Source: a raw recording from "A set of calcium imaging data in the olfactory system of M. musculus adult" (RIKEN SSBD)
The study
Two-photon GCaMP imaging in living adult mice of olfactory sensory neurons (cell bodies in the epithelium, axon terminals in the bulb) and of mitral/tufted cell dendrites in bulb glomeruli. Nasal airflow is controlled; series vary airflow rate, odor, odor dilution, and periodic versus continuous airflow.

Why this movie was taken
It is one trial (field anterior2, trial 1) of the airflow-rate series, filming mitral/tufted dendrites in glomeruli with airflow at rate 50 (probably mL/min); no odor is named. The GCaMP variant is not recorded. Both panels show the same 509 x 509 µm field, 1.99 µm per pixel. Left: fluorescence, gray, fixed contrast, gamma 0.8, lightly smoothed. Right: dF/F against the 0-9 s mean, blurred by 4 µm: black no change, red +30%, yellow +80%, white +150% or more, blue -25%, cyan -50%. There are 104 frames, 0.429 s apart, from 0.0 to 44.2 s, with a 3-frame running mean. Stimulus times are not recorded; onset at about 13 s is only inferred from sampled trials of the series, and no end time is given. Motion and bleaching are uncorrected, detector offset is not subtracted, and sniffs cannot be resolved; fast flicker or banding may be aliasing.

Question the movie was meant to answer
Does the calcium signal in mitral/tufted dendrites change during nasal airflow at this rate and, if so, where, when and in which direction?

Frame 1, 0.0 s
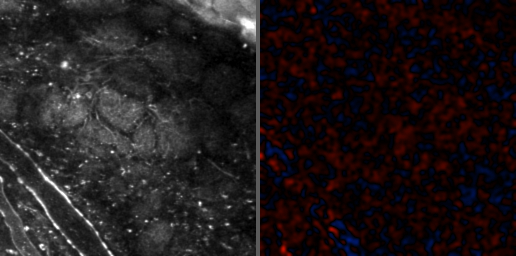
The mitral and tufted cells are at rest here, before the inferred airflow onset. GCaMP outlines their apical dendrites, which branch into rounded tufts; a cluster of these glomeruli lies mid-field, with fine dendrites converging between them and dimmer tufts around. Most mitral and tufted cell bodies would lie deeper, but a ring about 12-15 µm across beside the converging dendrites looks like a cell body with a dark nucleus, of the size and position described for external tufted cells (PMC4153298). The paired bright lines flanking a dark lumen are probably walls of surface blood vessels, and many scattered puncta are perhaps autofluorescent deposits; neither should be read as neuronal activity.

From other work, each glomerulus collects axons of sensory neurons sharing one odorant receptor. Their glutamate drives the tuft, while local interneurons restrain it, so dendritic calcium reports excitation after inhibition. Some sensory neurons also respond to airflow itself: about half of glomeruli receive airflow-driven input, with strengths that differ between glomeruli (PMC13116878). Airflow without a named odor might therefore excite some glomeruli and, through interneurons, suppress others. This trial tests that at rate 50.

For now, no glomerulus stands out: dF/F is a weak mottle of small rises and falls, on average 1-2% above the later mean. This frame belongs to its own baseline, so near-zero change is expected; it does not prove silence, because steady firing or sniff-locked input would be absorbed into that mean. Paired rises and falls along the vessels probably reflect slight tissue movement.

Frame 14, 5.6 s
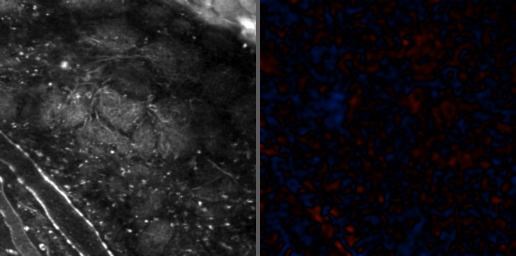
The mitral/tufted dendrites show small, brief fluctuations before the inferred airflow onset, with no sustained response. Some of these weak changes fill whole glomeruli. The tuft below the central one dips by about 4% early, then rises slightly with the central glomerulus and the outer tuft of the isolated pair, by 3-6% around 3.9 s, while a tuft beside the cluster dips by about 2%. By 5.6 s those rises have faded and the glomerulus on the other side of the central one is slightly below baseline.

Such glomerulus-wide flicker is probably ongoing activity. In other work, tufts sharing a glomerulus are synchronised by gap junctions and glutamate spillover, and receive sniff-locked input, which this sampling could alias into slow swings. Slight focal drift remains possible, though opposite signs in neighbouring tufts make a uniform drift less likely. Averaged over a tuft, these changes stay within about 6%, which sets the floor that any airflow response must exceed and outlast.

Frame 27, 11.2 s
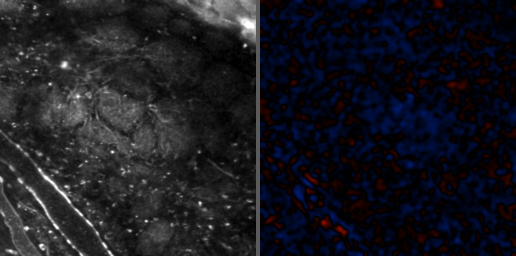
The mitral/tufted dendrites are still fluctuating around rest as the inferred airflow onset approaches, and no glomerulus has entered a lasting response. The central tuft dips by about 4% near 6.4 s and the tuft above it by about 3% near 7.3 s. At 9.4 s the tuft below the central one and those on the side of the cluster away from the vessels rise by 2-4%. By 10.3 s the lower tuft is still raised while the broad tuft near it has already fallen below baseline, and by 11.2 s that shallow dip includes the central glomerulus.

Because neighbouring tufts part company within about a second, each glomerulus probably follows its own balance of sensory drive and local inhibition, although aliased sniff rhythm could produce the same shifting phases. The broad tuft's dip, about 6% at 10.7 s, is the deepest so far but already shrinking by 11.2 s, so I would not call it suppression. These last frames lie outside the baseline window, yet activity stays close to that mean. Paired changes along the vessel walls are still small and suggest slight tissue displacement.

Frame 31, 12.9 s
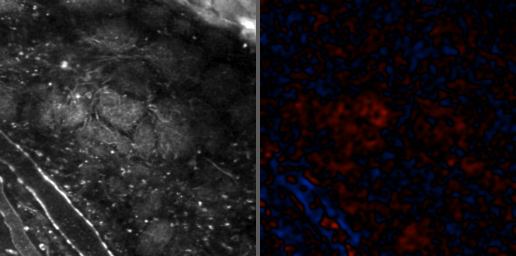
Several mitral/tufted tufts swing from a shallow dip into a shared rise, which may be the start of the airflow response. At 11.6 s the central glomerulus and its neighbour away from the vessels are still 3-4% below baseline. By 12.0 s the dip is mostly confined to the central tuft, while the tuft below it and the outer isolated tuft begin to rise. Both reach about 4% by 12.4 s. The central glomerulus reverses from -4% to +5% between 12.0 and 12.9 s and is then raised together with the tufts on its vessel side, its other neighbour only weakly.

The staggered order could mean that sensory drive overcomes local inhibition at different times in different glomeruli, though aliased sniffing could also produce it. The rise is only 3-5%, no larger than the one in a similar group around 3.9 s, so only persistence would separate a response from ongoing flicker. The running mean can also make an onset look slightly early. Signal along the vessel falls again, through slight displacement or a small change in calibre, but neither would easily explain tuft-shaped rises.

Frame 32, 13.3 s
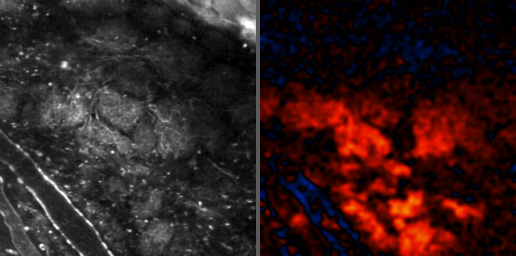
Many mitral/tufted tufts now become strongly excited, far beyond the earlier flicker and close to the inferred airflow onset. The tuft below the central glomerulus gains about 30%, the broad tuft beside it about 20%, the vessel-side tuft about 16%, and the isolated pair 35-37%. Dimmer neuropil along the vessel brightens by about 17%. GCaMP fluorescence itself increases while dendrites and puncta stay in place, so displacement alone cannot explain this.

The order across the field says little about the circuit. Signal grows steadily along the slow scan direction, from nothing on the far side of the cluster, which is sampled first, to its largest in the isolated pair, sampled last. Such a gradient is what one abrupt, shared onset partway through a scan would give, and the running mean blends that scan with earlier resting ones, so the real onset may be up to about 0.4 s later and the real jump larger.

Excitation still looks selective among tufts scanned together: the central glomerulus gains about 10% against 16% in its vessel-side neighbour, and the small tuft wedged beside it stays near rest although adjacent tufts rise by 20-30%. Airflow-sensitive receptor input probably differs between glomeruli, with local inhibition perhaps holding some back. The central rise I treated as a possible onset was more likely flicker.

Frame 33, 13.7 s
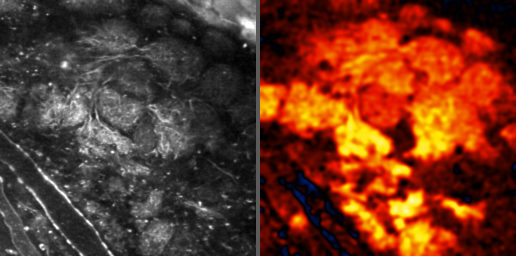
Excitation now involves nearly every mitral/tufted tuft in the field, so the airflow response is broad but graded. The tufts already active at 13.3 s, below and beside the central glomerulus and in the isolated pair, climb to about 55-85%. The dimmer tufts on the far side of the cluster jump from baseline to about 35-45% in one frame interval and emerge as distinct rounded glomeruli. The fine dendrites converging between them brighten to about 50%, which suggests calcium entry along the dendritic shafts as well as in the tufts, probably with firing.

The central glomerulus joins at about 30%, so its small gain earlier was a weaker response, not exclusion. The far tufts' apparent lag follows the scan direction and needs no biological delay; allowing for the running mean, they go from rest to near their full rise within a single scan, so the field was probably excited almost synchronously. Neither effect would spare the small tuft wedged among strongly excited neighbours: it gains only about 7%, without dipping, perhaps because its receptor input is insensitive to airflow or is balanced by local inhibition.

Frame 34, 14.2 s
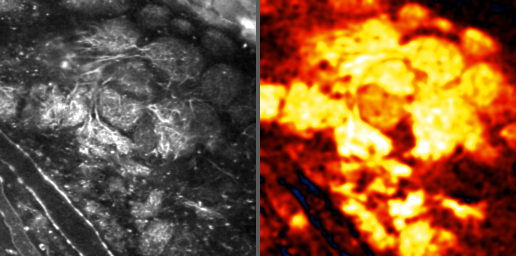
The mitral/tufted dendrites are still accumulating calcium, so airflow-locked drive probably continues to outweigh local inhibition, although the running mean stretches what may be a nearly step-like rise. The far-side tufts, at about 35-45% at 13.7 s, roughly double to 75-100%. The tuft below the central glomerulus passes about 120%, while the isolated pair gains less, at 100-120%, and may be nearing its plateau. This catching-up supports sampling delay, rather than weaker drive, as the main reason for the far tufts' lag.

The converging dendrites now match or exceed many tufts. Their high surface-to-volume ratio favours a large calcium rise when spikes invade them, though spikes are not measured here. The central glomerulus reaches about 60%, unevenly across its tuft. High resting fluorescence lowers its percentage relative to dim tufts, but it also lags equally bright neighbours on its vessel side and below it, so its weaker response persists. The wedged tuft is only about 17% up, which could be spill from its neighbours' out-of-focus light. The brightest punctum beside the dendrites gains only about 20%, against about 110% in the dendrites, supporting a non-neuronal deposit.

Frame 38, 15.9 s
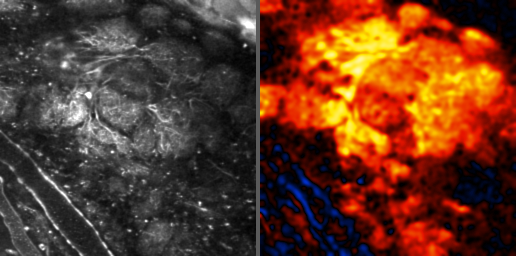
The mitral/tufted response peaks near 14.6 s and then collapses, so the first excitation is transient. Around the peak many tufts and converging dendrites exceed 120%, and the central glomerulus reaches about 78%. The isolated pair falls first, clearly by 15.0 s, and is at 23-29% by 15.9 s. The tuft below the central one and the dendrite-rich far side keep 65-80%, while the central glomerulus drops to about 36%. Receptor adaptation and GABA from periglomerular interneurons, which in other work dampens sensory terminals, could cut the drive; without an end time, I cannot exclude a brief stimulus.

The ring-shaped cell body beside the converging dendrites keeps filling with calcium as the tufts empty: it passes 100% at 15.0 s and is still there at 15.9 s, its dark nucleus hidden. A triangular cell body between the far-side tufts also outlasts its surroundings. Their place and size suggest external tufted cells, which relay sensory input to mitral cells (PMC6709216); prolonged firing or slower somatic clearance could explain the lag.

The wedged tuft peaks at about 30% at 15.0 s, slightly after its neighbours, and keeps 24%, so spill alone fits less well than weak, late excitation. Along the large vessel both walls begin to move apart, by about 1 µm, so its darker lumen probably marks early dilation rather than a focal shift.

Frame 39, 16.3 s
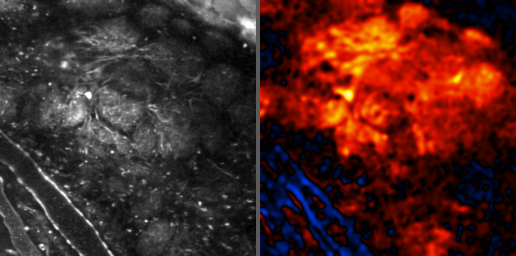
Excitation is draining from most mitral/tufted tufts at once, probably because sensory drive has fallen below what local inhibition and calcium pumps remove. The broad tuft beside the central glomerulus, away from the vessels, drops from about 56% to 24% in one frame interval, the tuft below the central one from about 65% to 33%, and the dendrite-rich far-side tuft from 79% to 51%. So steep a fall suggests that firing is strongly reduced, not just slowly adapting, although the unknown GCaMP variant limits this inference. The neuropil between the cluster and the isolated pair is nearly back at baseline.

The central glomerulus falls less steeply: its core slips only from about 38% to 33% and now rivals neighbours that had exceeded it. It may have slower or renewed input. The wedged tuft slips from 24% to about 14%, ending its weak response along with the others.

The ring-shaped cell body beside the converging dendrites does not follow the tufts and stays above 100%, so its firing probably continues or its soma clears calcium more slowly than thin dendrites. The vessel keeps widening, to about 1.3 µm above rest, as expected if dilation trails the neural response.

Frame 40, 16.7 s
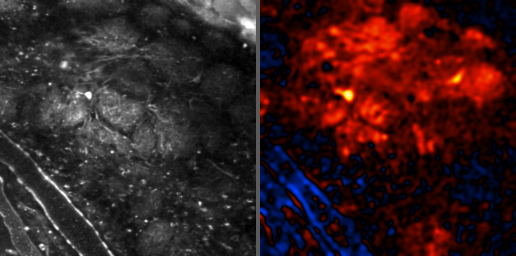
Excitation keeps draining from the mitral/tufted tufts, and where it clears fastest sensory drive has probably almost stopped, leaving calcium pumps and GCaMP's own decay to set the pace. The dendrite-rich far-side tuft falls from about 51% to 29%, the converging dendrites from 48% to 24%, the tuft below the central glomerulus from 33% to 17%, and the broad tuft away from the vessels to about 11%. The wedged tuft is at 9%, so it was at most weakly recruited.

Decline is uneven. The central glomerulus goes from about 30% to 21%, and the large tuft near the edge of the field, beyond the cluster, from 41% to 27%, each losing a smaller fraction than most neighbours, which suggests weak continuing input or slower clearance there. Dendrite segments crossing the broad tuft stay near 20-30% as the tissue around them empties; they keep their place and shape, so they probably hold real residual calcium.

Two cell bodies now stand out from the emptying tufts: the ring-shaped one beside the converging dendrites, still above 100%, and the triangular one between far-side tufts, near 60%. Both are probably external tufted cells whose calcium outlasts that of the dendrites. The vessel lumen darkens further as its walls move apart.

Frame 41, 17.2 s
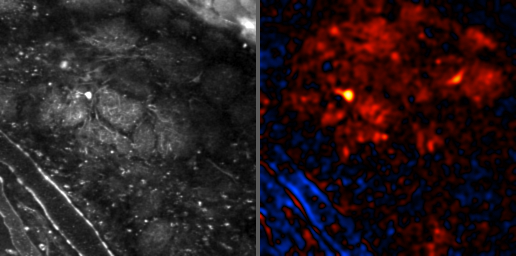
The mitral/tufted response is now close to extinguished, and the glomeruli that had lagged are emptying too, so sensory drive has probably dropped across the whole field. The central glomerulus falls from about 21% to 14%, and the large edge tuft from 27% to 15%. Their slower decline was therefore brief, and sustained input there now looks unlikely. The dendrite-rich far-side tuft slips to about 16% and the converging dendrites to 9%, while the broad tuft away from the vessels is near rest apart from its dendrite segments.

What remains separates by compartment. Tufts fade together, as expected when pumps clear calcium and GCaMP releases it, whereas the ring-shaped cell body stays above 100% and the triangular one near 45%. Larger cell bodies probably clear calcium more slowly, and these juxtaglomerular cells may also have fired longer.

The large vessel is now about 2 µm wider than at rest, both walls having moved outward while neighbouring puncta hardly shift. That fits dilation following synaptic activity; in the bulb, pial arterioles dilate after the arterioles deeper in the tissue (PMC8270975). No tuft drops clearly below baseline, so there is no rebound suppression yet.

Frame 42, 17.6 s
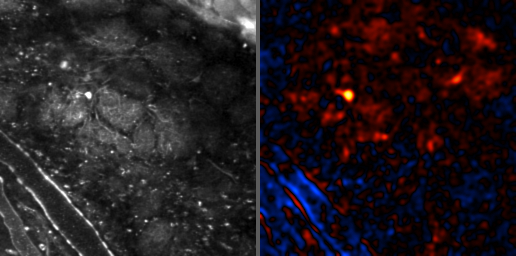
The mitral/tufted tufts are returning to rest, and calcium clearance with GCaMP's own decay is probably now most of what is left of the response. The dendrite-rich far-side tuft falls from about 16% to 8%. Since 16.3 s it has lost 43-48% of its remaining signal per frame, close to an exponential decay with little continuing drive.

The central glomerulus drops from about 14% to 6%, at least as steeply as its neighbours. This argues against slow clearance there: its slower decline was probably slightly longer excitation. A patch of tuft at the far edge of the field retains about 16%.

The ring-shaped cell body, still near 100%, and small spots along the border of the tuft below the central one fade more slowly than the tufts. The spots were faint at rest and brightened with the response, so they probably hold lingering calcium in thick dendrites or small cell bodies. Signal inside the large vessel is about 8% below baseline and its walls are still moving apart, so this loss reflects dilation and reports nothing about inhibition.

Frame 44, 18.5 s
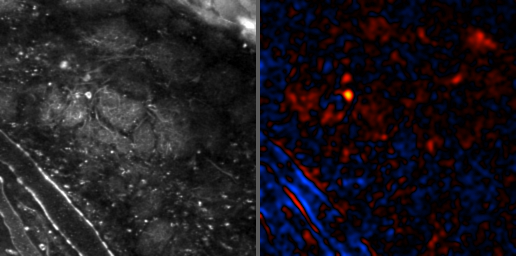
The mitral/tufted excitation has nearly finished decaying, and the wedged tuft, only weakly recruited at the peak, now lies slightly below rest. The dip averages about 2-3% at 18.0-18.5 s, while the central tuft beside it remains about 4% raised. Local inhibition outlasting the excitatory drive could do this. However, it is no stronger than the pre-airflow dips, so I would call this possible weak suppression, not an established response.

The central glomerulus and far-side tufts slip to about 3-5%, with the dim neuropil between them around baseline, consistent with clearance without renewed drive. The vessel-side tuft holds near 6%, and a patch of tuft at the far edge of the field stays near 15%.

The ring-shaped cell body dims from near 100% to about 60% and its dark nucleus reappears, as expected when cytosolic calcium falls. A smaller body next to it brightens over the same second, from about 13% to 23%, so it is probably a neighbouring cell becoming active on its own. The large vessel reaches about 2.6 µm, or 6%, above its resting width.

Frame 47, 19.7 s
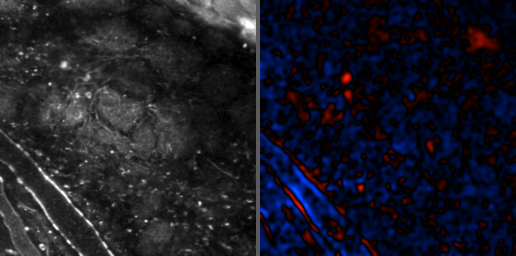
The mitral/tufted tufts complete their return to rest, ending an excitation that lasted about six seconds from the inferred onset. The central glomerulus is still faintly raised at 18.9 s but indistinguishable from baseline by 19.7 s, and the far-side tufts keep only scattered traces. Either the airflow has stopped or the circuit has adapted to it; with no recorded end time, I cannot tell which.

Much of the field now settles about 2% below rest, without following glomerular borders. Bleaching or a slight focal shift explains this at least as well as widespread inhibition. The wedged tuft averages about 6% below rest but no longer stands out clearly from its surroundings, which weakens my suggestion of suppression there.

Single cells go their own way. The ring-shaped cell body falls to about 17%, while the smaller body beside it peaks near 29% at 19.3 s, after the tufts have emptied. Opposite changes in two adjacent bodies are hard to explain by displacement, so the second cell is probably firing independently. The edge patch fades only slowly, from 15% to 11%, which suggests weak continuing input. The large vessel is still about 2.5 µm wider than at rest.

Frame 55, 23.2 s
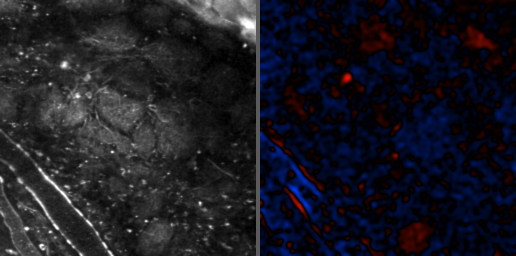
Two mitral/tufted tufts become weakly active again while most of the field stays at rest, so this looks like a return to glomerulus-by-glomerulus activity rather than a second field-wide response. A far-side tuft, at rest by 20.2 s, rises gradually from about 21.0 s to roughly 5%, and to 12% in its brightest part, by 22.7 s. The outer tuft of the isolated pair is quiet at 21.9 s, yet by 22.7 s it is raised by about 6% across its rounded outline and holds at 23.2 s. Its companion does not follow.

The isolated tuft rose by a similar amount before the inferred onset, so ongoing, perhaps sniff-locked, input is the simplest explanation. Its sharp outline makes a focal shift less likely, but a delayed response to airflow or its offset remains possible. The broad tuft away from the vessels dips by about 5%, too weakly to call suppression.

The ring-shaped cell body is back at rest by 21.4 s, while the smaller body beside it fades to about 10% and then rises again to about 24% by 23.2 s, so it is active on its own. The edge patch declines slowly, to about 8%. The large vessel is narrowing again, still about 1.6 µm above its resting width.

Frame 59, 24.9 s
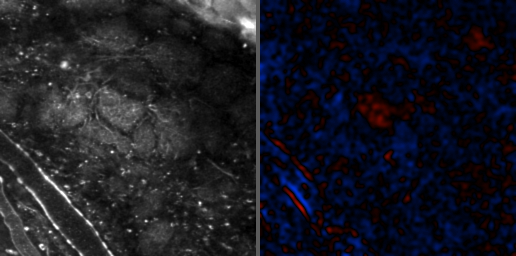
Weak activity passes from one set of mitral/tufted tufts to another, which supports ongoing glomerulus-by-glomerulus input rather than a renewed field-wide response. The outer isolated tuft fades from about 6% to 2% by 23.6 s, and the far-side tuft is near rest by 24.0 s. The central glomerulus is patchily raised at 23.6 s, averages about 4%, with its brightest part near 13%, from 24.0 s, and holds through 24.9 s, when weak signal also reaches its border away from the vessels.

Since its dendrites share their input, this probably reflects renewed sensory drive or relaxed inhibition, perhaps sniff-locked. The rise equals the pre-airflow flicker in size, so it needs no link to the stimulus. The smaller cell body near the converging dendrites returns to rest by 24.5 s without any matching change in the central tuft, so the two are probably driven separately.

The wedged tuft lies about 6% below rest, little beyond the usual flicker. The edge patch shrinks to about 5%. The large vessel continues to relax, to about 1.3 µm above its resting width.

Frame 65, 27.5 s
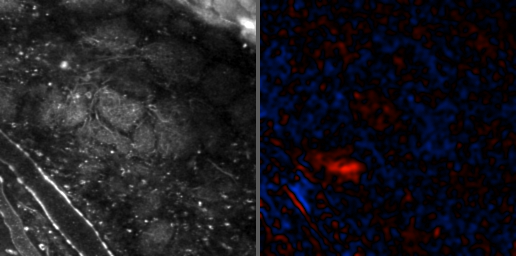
Mitral/tufted dendrites in the dim neuropil between the cluster and the vessels are probably being recruited alone, while the central glomerulus stays only faintly raised. A faint rise there at 25.7 s strengthens in nearly every frame until the core averages about 23% and its brightest part about 30% by 27.5 s, well above the flicker. It builds over roughly 2 s, whereas the main response, in which the same patch took part, jumped within about one scan. That suggests accumulating local input or gradually released inhibition rather than a synchronous airflow drive.

The patch is elongated with a diffuse extension toward the vessels, so I cannot confirm that it is one glomerulus; low resting fluorescence also makes small gains look large. Tissue displacement is unlikely: the puncta around the patch stay in place, and the vessel keeps an almost steady width, about 1 µm above rest, while the signal grows.

The central glomerulus stays near 3-4%, and the outer isolated tuft rises weakly again, by about 2-3%. The edge patch fades to about 2%, so any sustained input there has waned. The wedged tuft's shallow dip also clears, consistent with flicker.

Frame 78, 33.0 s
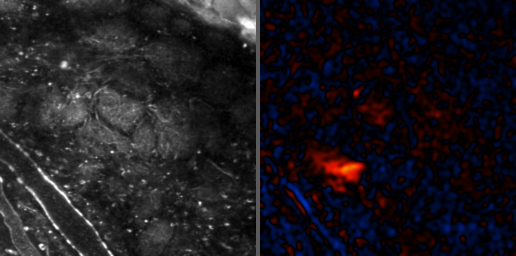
Mitral/tufted dendrites in the neuropil patch between the cluster and the vessels are probably held in sustained local excitation. The patch's core climbs from about 23% to just over 40% by 30.5 s, with its brightest part near 50%, and then stays at 33-41% through 33.0 s, dipping slightly at 29.2 and 32.2 s. The main response collapsed within seconds of its peak. With calcium being pumped out throughout, such a level implies continuing input, perhaps a slow depolarisation of the tuft, repeated bursts, or lasting relief from inhibition. The core stays in place among unmoving puncta and a faint small tuft with its own texture emerges in the fluorescence, further arguing against displacement. Delayed, post-airflow and spontaneous activity cannot be separated here.

Elsewhere, weak recruitment rotates. The central glomerulus is slightly below rest at 29.2 s and patchily raised again, by about 4%, at 33.0 s. The outer isolated tuft peaks at about 9%, and dim neuropil near a lone fine process at about 5%, around 31.3 s, then both fade. The wedged tuft rises by about 4% between 30.0 and 32.2 s, within earlier flicker.

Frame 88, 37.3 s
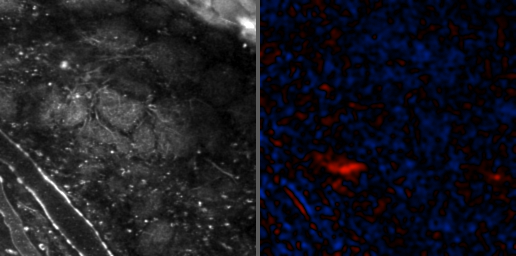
The mitral/tufted dendrites in the neuropil patch between the cluster and the vessels are slowly losing their sustained excitation. Its core peaks at about 46% at 33.5 s, its brightest part near 60%, and slips to about 21% by 37.3 s. The main response lost a similar fraction in roughly one frame interval, so input here is probably tapering rather than stopping. The patch keeps its shape, as expected of one dendritic group.

Meanwhile, the wedged tuft, only weakly recruited by the main response, becomes active on its own. It fills its outline at about 10% from 34.3 to 35.2 s, roughly twice its earlier flicker, and fades by 36.5 s. It therefore has working dendrites and indicator, which favours weak airflow input or local inhibition as the reason for its small response. The central glomerulus fades as the vessel-side tuft rises briefly, mostly in one part, around 36.0-36.5 s, continuing the rotation.

By 37.3 s much of the field lies 1-2% below rest without tuft borders, so bleaching or focal shift is likelier than inhibition. A small spot at the tip of the lone process may also be displacement.

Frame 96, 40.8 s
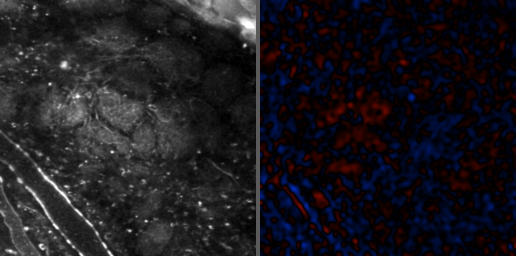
The neuropil patch between the cluster and the vessels is finally losing its sustained excitation, while weak activity moves through the central mitral/tufted tufts. The patch's core holds at 16-18% until 39.5 s, then falls to about 13% by 40.3 s and 8% by 40.8 s. That last step approaches the decay rate after the main response, so its input, which I described as tapering, has now probably largely stopped.

The vessel-side tuft begins to rise at about 38.6 s, followed by the wedged tuft, which reaches about 5% at 39.0 s, and part of the central glomerulus. The wedged tuft is back near rest by 40.3 s, as the central glomerulus and the tuft below it average about 4%, with brighter parts near 10%. Meanwhile the broad tuft away from the vessels dips by about 4%. Opposite signs in neighbouring tufts favour separate balances of sensory drive and inhibition over a uniform focal shift, although all these changes are no larger than the pre-airflow flicker and aliased sniffing remains possible.

The diffuse dip at 37.3 s has recovered, so bleaching alone cannot explain it.

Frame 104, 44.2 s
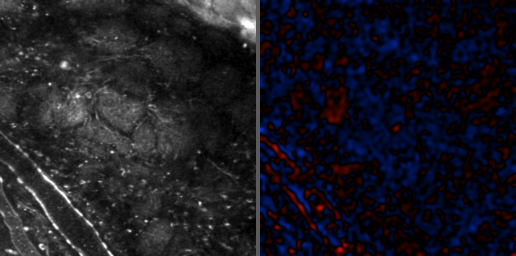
The mitral/tufted tufts end the trial near rest, still flickering one glomerulus at a time. The central glomerulus averages about 6%, with its brightest part near 14%, at 41.2 s as the tuft below it falls to rest, then reaches baseline by 42.0 s. With a diffuse dip beneath it, that fall needs little more than calcium clearance and GCaMP decay, so its input probably stopped abruptly. Part of the vessel-side tuft brightens last, to about 11% at 44.2 s.

The neuropil patch between the cluster and vessels empties to about 3% by 41.6 s, supporting the view that its input had largely stopped, and then recovers only weakly, to about 8% at 42.9 s and 5% at the end, within the usual flicker. The large vessel is back to within about 0.4 µm of its resting width. Both its walls now lie slightly to the same side, so the last paired changes along it reflect a small sideways drift, not renewed dilation.

Overall, the movie shows one broad, graded, transient excitation near the inferred airflow onset, longer-lasting calcium in a few juxtaglomerular cell bodies, a delayed vessel dilation, and later local activity of uncertain cause. No tuft shows convincing, lasting suppression.

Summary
In other work, each glomerulus pools sensory axons sharing one odorant receptor. Their glutamate excites mitral/tufted tufts while local interneurons restrain them, so GCaMP reports the calcium left by that balance. Until about 13 s, tufts only flickered, within about 6%, often glomerulus by glomerulus. Near the inferred airflow onset nearly all were then excited. The signal first appears in the 13.3 s frame, but its spread across the field follows the scan and the running mean, so the onset was probably abrupt, shared and nearer 13.7 s. Calcium peaked near 14.6 s, above 110% in many tufts but about 78% in the central glomerulus and 30% in a small wedged tuft. The signal then collapsed from 15.0 to 17.6 s, at a rate suggesting that drive had largely stopped, and reached rest by 19.7 s. Adaptation, interneuron inhibition or airflow ending could explain this. Cell bodies beside the tufts stayed bright for seconds longer, and a large vessel widened by about 6%, peaking at 18-20 s. Later, weak activity moved between tufts, and one neuropil patch rose from 25.7 s, reached about 45% in its core at 33.5 s, and was nearly empty by 41.6 s.

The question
Partly. Dendritic calcium clearly rises, strongly and transiently, across nearly the whole field. Frames at 13.3-14.6 s show recruitment and peak, 15.0-17.6 s the decline, and 0-12 s the much weaker flicker it exceeds. The rise is graded: strong below and beside the central glomerulus and in the isolated pair, weaker in the central glomerulus even against equally bright neighbours, and only about a fifth to a quarter as large in the wedged tuft. No tuft shows convincing, lasting suppression; the dips are shallow and confounded by bleaching and displacement. The attribution to airflow is less clear: onset is inferred, the end is unknown, and one trial cannot exclude a coincident deep sniff, arousal or residual odor. Airflow-driven input that is widespread and differs between glomeruli is known from other work (PMC13116878).

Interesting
1. The wedged tuft gains at most 30% while its neighbours reach 110-140%, yet becomes active alone, at about 10%, at 34.3-35.2 s. Its receptor input may be airflow-insensitive or locally inhibited. The weak response is fairly secure; its cause is not. Repeat trials, imaging of its sensory terminals and local GABA-receptor block would separate these.

2. A ring-shaped cell body beside the converging dendrites peaks about a second after the tufts, stays above 100% until about 17.2 s and is at rest only by 21.4 s; a smaller neighbour rises at 19.3 and 23.2 s, after the tufts have emptied. Size and place suggest external tufted cells (PMC4153298), but their identity is unproven. Prolonged firing and slow somatic clearance both fit. Fast imaging with targeted recording would decide.

3. The large vessel near the tufts widens from about 46 to 48 µm between 15 and 18 s, both walls moving outward while nearby tissue hardly shifts, and has largely relaxed by 26 s. This is probably functional hyperaemia, in line with the delayed pial dilation described in the bulb (PMC8270975). I am fairly confident of the widening, less of the vessel being an arteriole. A plasma dye, with and without airflow, would test it.

4. The neuropil patch near the vessels, which joined the main response, builds again over seconds and stays active for about 15 s. Slow tuft depolarisation or disinhibition is possible. I am fairly confident that it is calcium, since its surroundings do not move, and unsure of any link to airflow. No-airflow trials and recorded respiration would test this.

